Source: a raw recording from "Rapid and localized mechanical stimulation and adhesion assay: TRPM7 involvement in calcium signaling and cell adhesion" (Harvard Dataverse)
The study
The authors vibrate the soft gel beside single human umbilical vein endothelial cells (HUVECs) with a glass probe and record intracellular calcium. One series varies the gel coating; another compares TRPM7 siRNA with non-targeting siRNA.

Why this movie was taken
It is one of many recordings made to compare conditions, not chosen for what it shows. NORMAL is read as the control: 20 kPa polyacrylamide, crosslinker-activated and fully fibronectin-coated, no siRNA, 37 C. Left: DIC. Right: same field, YPet/ECFP ratio of the Cameleon calcium sensor (higher = more calcium), log scale: blue <=1.5, cyan 2.0, green 2.7, yellow 3.7, red >=5. Brightness follows sensor fluorescence; colour in dim areas is unreliable. 40x widefield; pixel size not recorded (about 0.4 µm, inferred). 16 unevenly spaced frames at 0, 30, 60, 90, 120, 150, 246, 251, 256, 266, 276, 286, 296, 306, 336, 366 s. Stimulus logged between frames 6 and 7 (150-246 s), while imaging was paused: the probe was set on the gel about 6 µm from the cell edge, vibrated (about 207 Hz) and lifted. The vibration is not filmed and the probe position is not logged. Fluorescence was smoothed and background-subtracted per frame; no bleach or drift correction.

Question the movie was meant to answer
Does the calcium ratio differ before and after the stimulus and, if so, where and for how long?

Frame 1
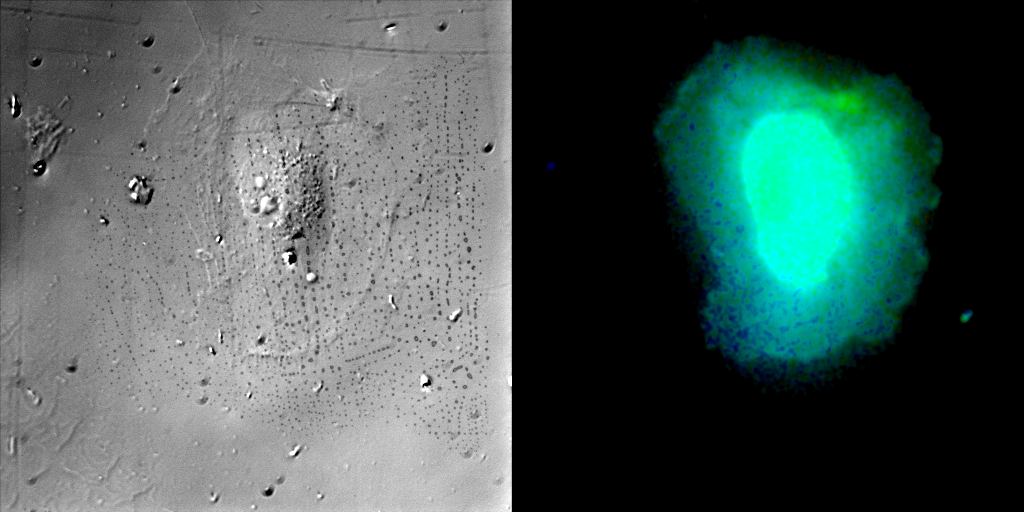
This is a single endothelial cell, the type that lines blood vessels, spread on a fibronectin-coated gel with no neighbour touching it. Integrins grip the fibronectin and connect it to the actin cytoskeleton, so movement of the gel should pull on the cell through its adhesions. Resting endothelial cells generally hold cytosolic calcium near 0.1 µM by pumping it out across the plasma membrane and into the ER. Force can raise it by opening membrane channels, with TRPM7 the candidate in this study, or by releasing ER stores through IP3 receptors. Cameleon reports this because calcium binding brings its ECFP and YPet closer, raising the ratio. The experiment asks whether vibrating the gel beside the cell does so.

Most of the cell now looks unstimulated: the ratio is fairly even, just above 2, through the thick cell body, where there is most sensor. The thin outer lamella carries too little signal for its mottled low ratios to mean much. One lamellar region beyond the cell body is the exception, reading about 2.5 to 2.6 over roughly 30 µm. It includes a refractile structure in DIC, where autofluorescence could contribute, but it extends well past it, so locally raised calcium is the more likely reading. A single frame cannot show whether it lasts.

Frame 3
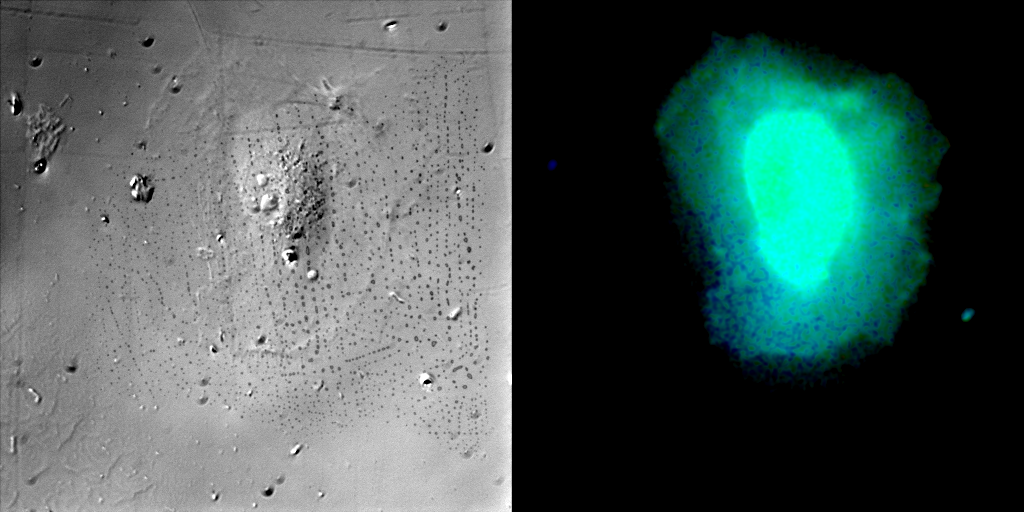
The cell is holding its resting calcium steady before any stimulus. By the logged schedule this third frame is at 60 s, and across all three frames the Cameleon ratio in the cell body stays just above 2. That is what balanced leak and pumping would give, and it begins to establish the baseline. One oval inside the cell body reads very slightly higher each time, about 2.2. It coincides with the smooth oval in DIC that holds a few round bodies, probably the nucleus with its nucleoli, so the sensor probably behaves slightly differently there; because it does not travel, it is not a wave.

The raised lamellar region had dropped to about 2.2 by the second frame and has stayed there, although the refractile structure remains in DIC. The sensor brightness there did not fall with the ratio, so bleaching of autofluorescent material is unlikely. A spontaneous calcium release or entry that ended within 30 s fits best, though a small movement between the two channel exposures cannot be ruled out.

The lamella edge on that side has changed from rounded lobes to more pointed protrusions, probably ordinary actin-driven remodelling.

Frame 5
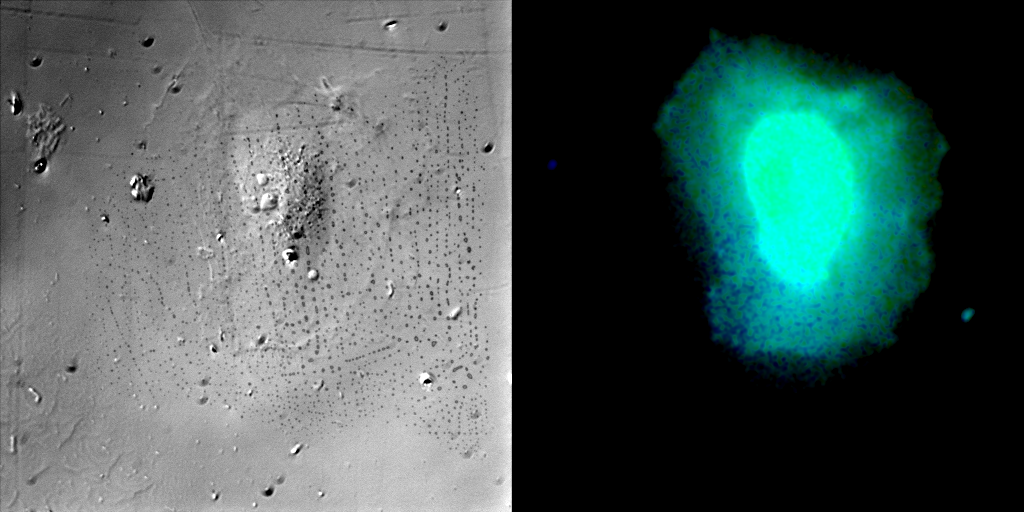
The cell is still at rest, and its calcium balance has now held for about two minutes: by the logged schedule this fifth frame is at 120 s, and the Cameleon ratio in the cell body remains just above 2 with no wave or upward drift. The probable nucleus still reads slightly higher, in the same place, so this is a standing feature of the cell or of the sensor inside it rather than a signal in progress.

The early local rise has not come back, so frequent calcium release at that site looks unlikely, although sampling every 30 s could miss events lasting a few seconds.

The lamella keeps remodelling while calcium stays level: some of the pointed protrusions on one edge have blunted and a small tip has formed elsewhere, as expected if actin assembly and retraction alternate locally. The cell body stays in place, so its adhesions are probably holding.

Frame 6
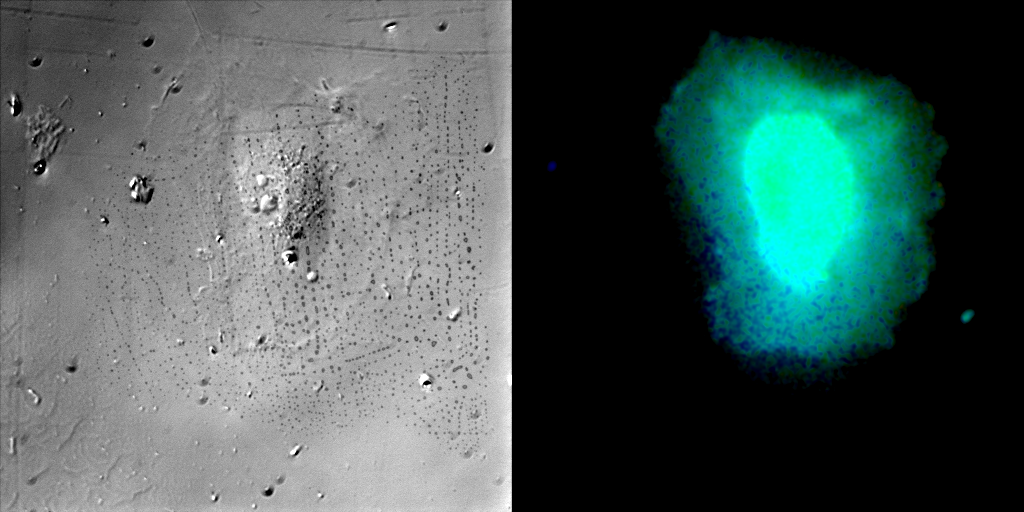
The cell reaches the end of its baseline with resting calcium still balanced. By the logged schedule this sixth frame is at 150 s, the last before the vibration, and the Cameleon ratio in the cell body remains just above 2, with the probable nucleus still slightly higher and no wave. More low-ratio speckle shows in the dim lamella along one flank and toward one end, but the signal there is too weak to call it a real calcium fall.

The lamella edge is still active: along one side its points have given way to rounded lobes, much as at the start. Over the whole baseline that flank has advanced by about 2 µm, while the opposite lower corner has withdrawn by 2 to 3 µm. Protrusion on one side and retraction on the other probably reflect local actin assembly and contraction, and they happen with no calcium change detectable in the cell body.

Five intervals of stable calcium make a useful reference, but imaging now pauses for 96 s, so a rise that recovers within that gap would be missed.

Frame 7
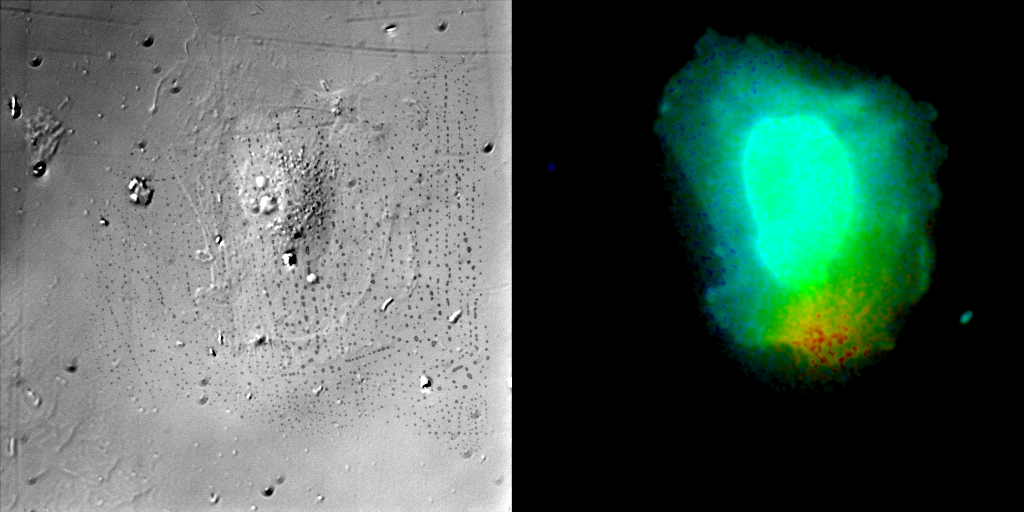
The cell now has a strong calcium rise confined to one end, the first large departure from its baseline. In this seventh frame, logged at 246 s just after the stimulus, the Cameleon ratio reaches about 3.5 to 4 in the lamella at that end, against 2.0 before. It falls to about 2.5 at the near tip of the cell body and 2.6 along one flank, and stays near 2 over most of the cell body and the far lamella. About a quarter of the cell is clearly raised.

Such a gradient suggests calcium entering or being released near that margin, then spreading inward while buffers and pumps limit it. The vibrated gel probably strained the membrane there and opened channels such as TRPM7. In an earlier study of vibrated HUVECs, removing external calcium abolished most responses, which favours entry as the trigger [PMC3203865]; local ER release or a small membrane leak would still look similar here. Local rises in that study lay near the probe, but the probe's position is unlogged in this movie, so its being nearest this end is a guess. The pause hid the onset, so one frame cannot tell whether the signal is spreading or fading.

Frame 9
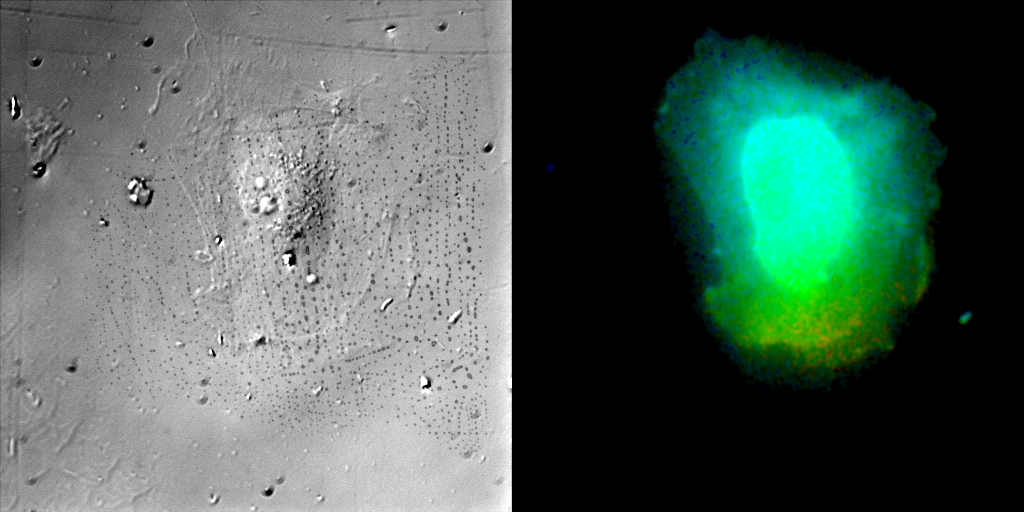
The calcium rise first spreads and then falls everywhere, all within about 10 s by the logged schedule (246 to 256 s). At 251 s the margin holds at about 3.5 to 4 while the raised zone extends 8 µm further into the cell body and about 14 µm sideways, an apparent front of 2 to 3 µm/s. The flank that was near 2 reaches about 2.9, and the tip of the cell body 2.8. By 256 s the margin has dropped to about 3.1 and both of these to about 2.5 to 2.7. Most of the cell body and the far lamella stay near 2.

Because the zone widened with no loss at its peak, calcium was probably still being supplied after imaging resumed. Then peak and surroundings fell together, so removal had overtaken supply and inward spread. Mechanosensitive channels closing after the vibration would fit, as would an ending ER release or a resealing membrane. A self-propagating wave looks unlikely, because the signal weakens with distance and has not crossed the cell. DIC shows no retraction, so the adhesions are probably still holding.

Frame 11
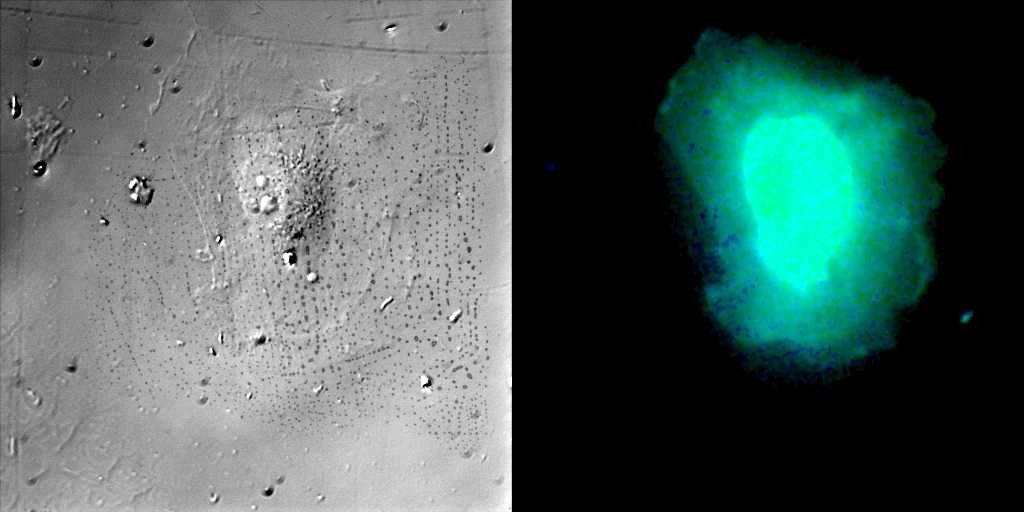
The cell clears almost all of its extra calcium within 20 s by the logged schedule (256 to 276 s). Most of the fall comes first: by 266 s the ratio at the responding end has dropped from about 3.1 to 2.3, some 14% of its peak rise, and the tip of the cell body is only slightly raised. By 276 s that end reads about 2.1, against 2.0 before the stimulus, and the gradient is almost gone.

So fast a return means the source has largely shut off while removal continues, probably through plasma-membrane pumps and SERCA uptake into the ER, helped by dilution into the cell. A lasting membrane tear now looks unlikely; brief channel opening, a short ER release or a quickly sealed leak all remain possible.

At 266 s alone, a patch roughly 15 to 20 µm across in the lamella at the opposite end reads about 2.3 instead of 2.1. The cell body between it and the responding end is at baseline, so it is probably not spreading calcium but a separate, small local event, and it is gone by 276 s. The cell keeps its spread shape, with no contraction visible in DIC.

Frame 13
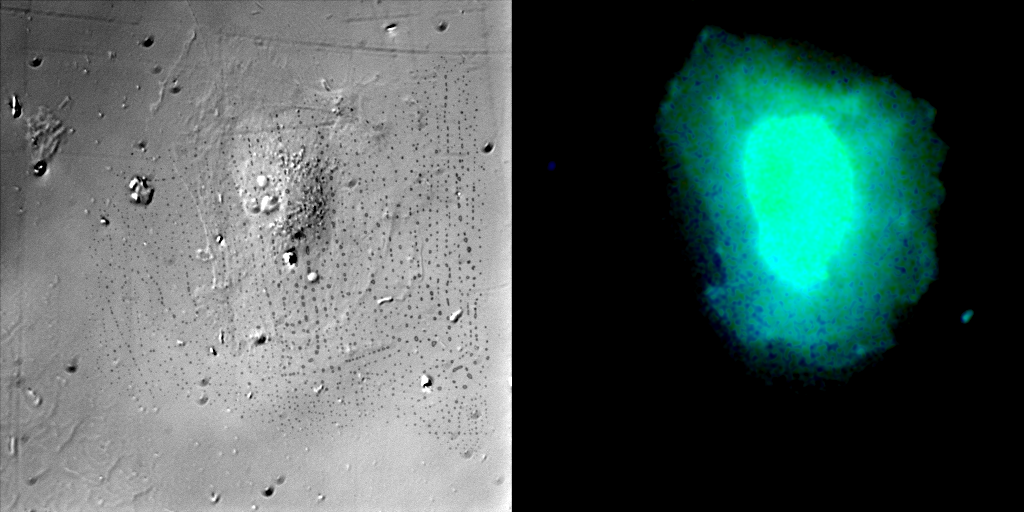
The cell finishes its recovery and returns to rest: at 286 and 296 s by the logged schedule, the Cameleon ratio in the cell body remains close to 2.1, with the probable nucleus slightly higher as before the stimulus and no second rise. Calcium entry or release has therefore not restarted at a detectable level, and removal again balances leak. In this cell, the response looks like a single local transient rather than the start of oscillations, although slower repeats could still come.

The lower tip of the cell body and the lamella beyond it drift marginally lower, the lamella from about 2.1 to 2.0. That only brings them back to their values before the stimulus, so this is the small tail of the recovery, completed some 50 s after the first frame that showed the rise, and not an undershoot. The low-ratio speckle that returns in the dim lamella is likewise a baseline feature.

The lamella remodels again: along one side, a rounded, brighter fold flattens into a more angular edge, probably through actin turnover. Because similar changes occurred at baseline, this need not be a response to the calcium rise.

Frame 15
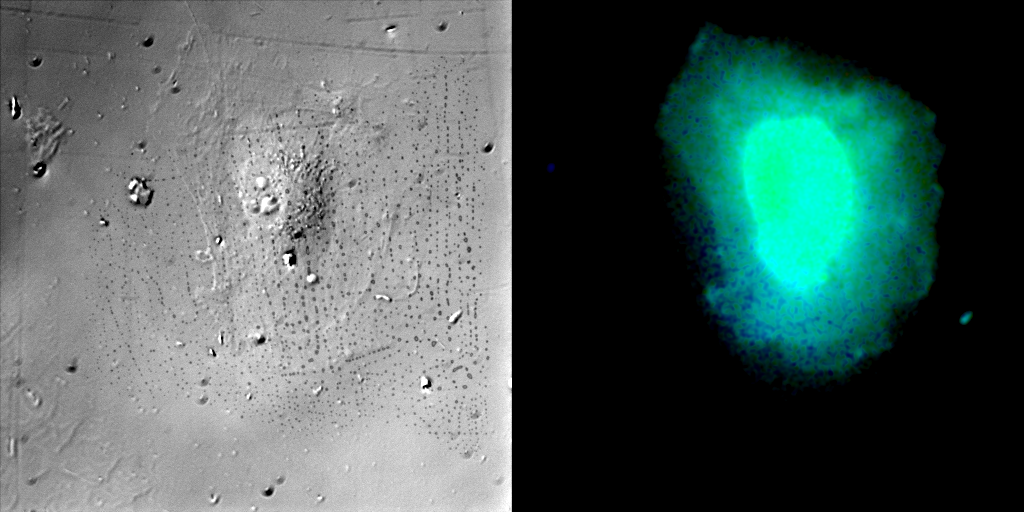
The cell stays at rest, with calcium entry and removal balanced about a minute after the gradient disappeared. By the logged schedule these frames run from 296 to 336 s, and the Cameleon ratio in the cell body stays close to 2.1, with the probable nucleus slightly higher as before and no new wave. The end that responded holds at 2.0, its value before the stimulus. This strengthens the reading of a single large response: whatever admitted or released calcium has not visibly reactivated, although 30 s sampling could miss a brief event.

Low-ratio speckle persists along one lower flank, but no more of it than before the stimulus. That flank is also where sensor signal has been falling as the lamella thins or withdraws, so the speckle fits weak signal and not a fall in calcium.

The lamella continues to remodel, with one scalloped margin becoming smoother and its angular lower corner rounding off, probably through local actin turnover. The cell remains spread, so there is no sign of contraction or widespread adhesion loss.

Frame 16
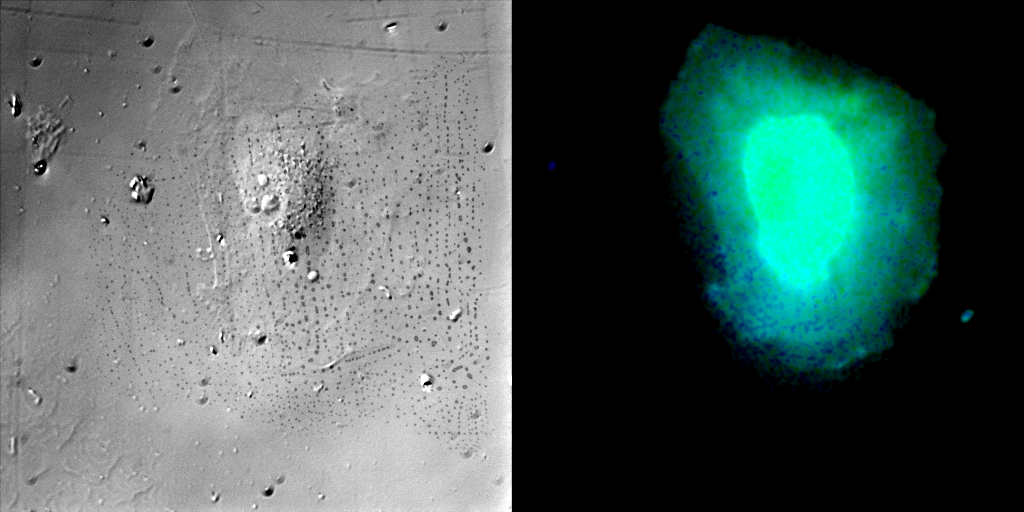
The cell ends the movie at rest, with calcium entry and removal still balanced 90 s after the gradient disappeared. At 366 s by the logged schedule, the Cameleon ratio in the cell body is still close to 2.1, with no new wave. The lamella that read high in the very first frame reads slightly higher again, about 2.3 against 2.2; it may be a small repeat of that local event, but the change is near the noise. In DIC a sharp ridge has appeared along the margin of the end that responded, perhaps a fold or ruffle built by actin. The cell remains spread.

For this cell, then, the ratio did differ after the stimulus, but only at one end. Most of the rise was gone within 20 s of the first post-stimulus frame and the rest within about 50 s. The hidden onset leaves its full duration and true peak unknown. Gel strain remains the likely trigger; setting down or lifting the probe could contribute, although in earlier work slow manual displacement of the gel by the same amount gave no response [PMC3203865]. One control cell cannot separate TRPM7 entry from ER release or a brief leak.

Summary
This endothelial cell grips a fibronectin-coated gel through its adhesions, so gel movement should pull on its cytoskeleton and membrane. Pumps in the plasma membrane and ER normally hold cytosolic calcium low. From 0 to 150 s the cell body showed that balance: its Cameleon ratio stayed just above 2, while the lamella remodelled.

At 246 s, after the unfilmed vibration, calcium was high at one end, with a ratio of about 3.5 to 4 in the lamella that fell toward the cell body. By 251 s the raised zone had widened with no loss at its peak, so calcium was probably still being supplied. By 256 s the whole zone was falling, with the margin at about 3.1, as expected if the source had weakened and removal dominated. By 276 s the gradient was almost gone, recovery was complete by 296 s, and the cell body stayed at rest until 366 s. The cell remained spread. Strain-opened channels such as TRPM7 are a plausible source, but ER release or a briefly sealed leak would look similar.

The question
Yes. The ratio differs before and after the stimulus, but only locally and briefly. At the responding end it was stable at about 2 in frames 1 to 6 (0 to 150 s), then about 3.5 to 4 in frames 7 and 8 (246 and 251 s), 3.1 in frame 9, 2.3 in frame 10 and 2.1 in frame 11 (276 s), reaching its baseline by frame 13 (296 s). Most of the cell body and the far end barely changed.

The movie answers "whether" and "where" clearly, but "how long" only partly. About 85% of the rise was gone 20 s after imaging resumed and the rest within 50 s, while the onset and possibly a higher peak lie in the 96 s gap. Without the probe position or an unvibrated control, it cannot show that the response faced the probe or that vibration alone caused it.

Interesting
1. The calcium rise did not regenerate across the cell (frames 7 to 10). In an earlier study of vibrated HUVECs, 80% of control cells responded globally and 20% only near the probe, and emptying ER stores or blocking PLC made most responses local [PMC3203865]. This cell resembles that local class, as if entry occurred with little IP3-driven ER amplification. Two other control cells of this dataset show both kinds, and one cell on uncoated gel responded throughout, so a fibronectin coat is not strictly required. I am confident of the confinement, but not of its cause. Imaging through the stimulus, with external calcium removed or ER stores emptied, would separate entry from release.

2. The margin at the responding end lay about 3 µm further out at 246 s than at 150 s and stayed out, and a ridge appeared there in DIC at 366 s. The transient could have promoted local actin assembly or ruffling. My confidence is low, because a margin at the far end, where calcium did not rise, advanced as much over the same pause, and similar remodelling preceded the stimulus. Labelled actin, unvibrated controls and calcium chelation would test the link.

3. Small calcium rises may occur in the lamella independently of the main response. A region about 30 µm across read about 2.5 at 0 s and was gone by 30 s, another at the far end read about 2.3 only at 266 s, and the first site may have risen slightly again at 366 s. The first two are well above the noise, and brightness did not change with them, so bleaching autofluorescence is unlikely. Movement between channels could still mimic them, so confidence is moderate. Faster imaging with a calcium-insensitive sensor control would decide.

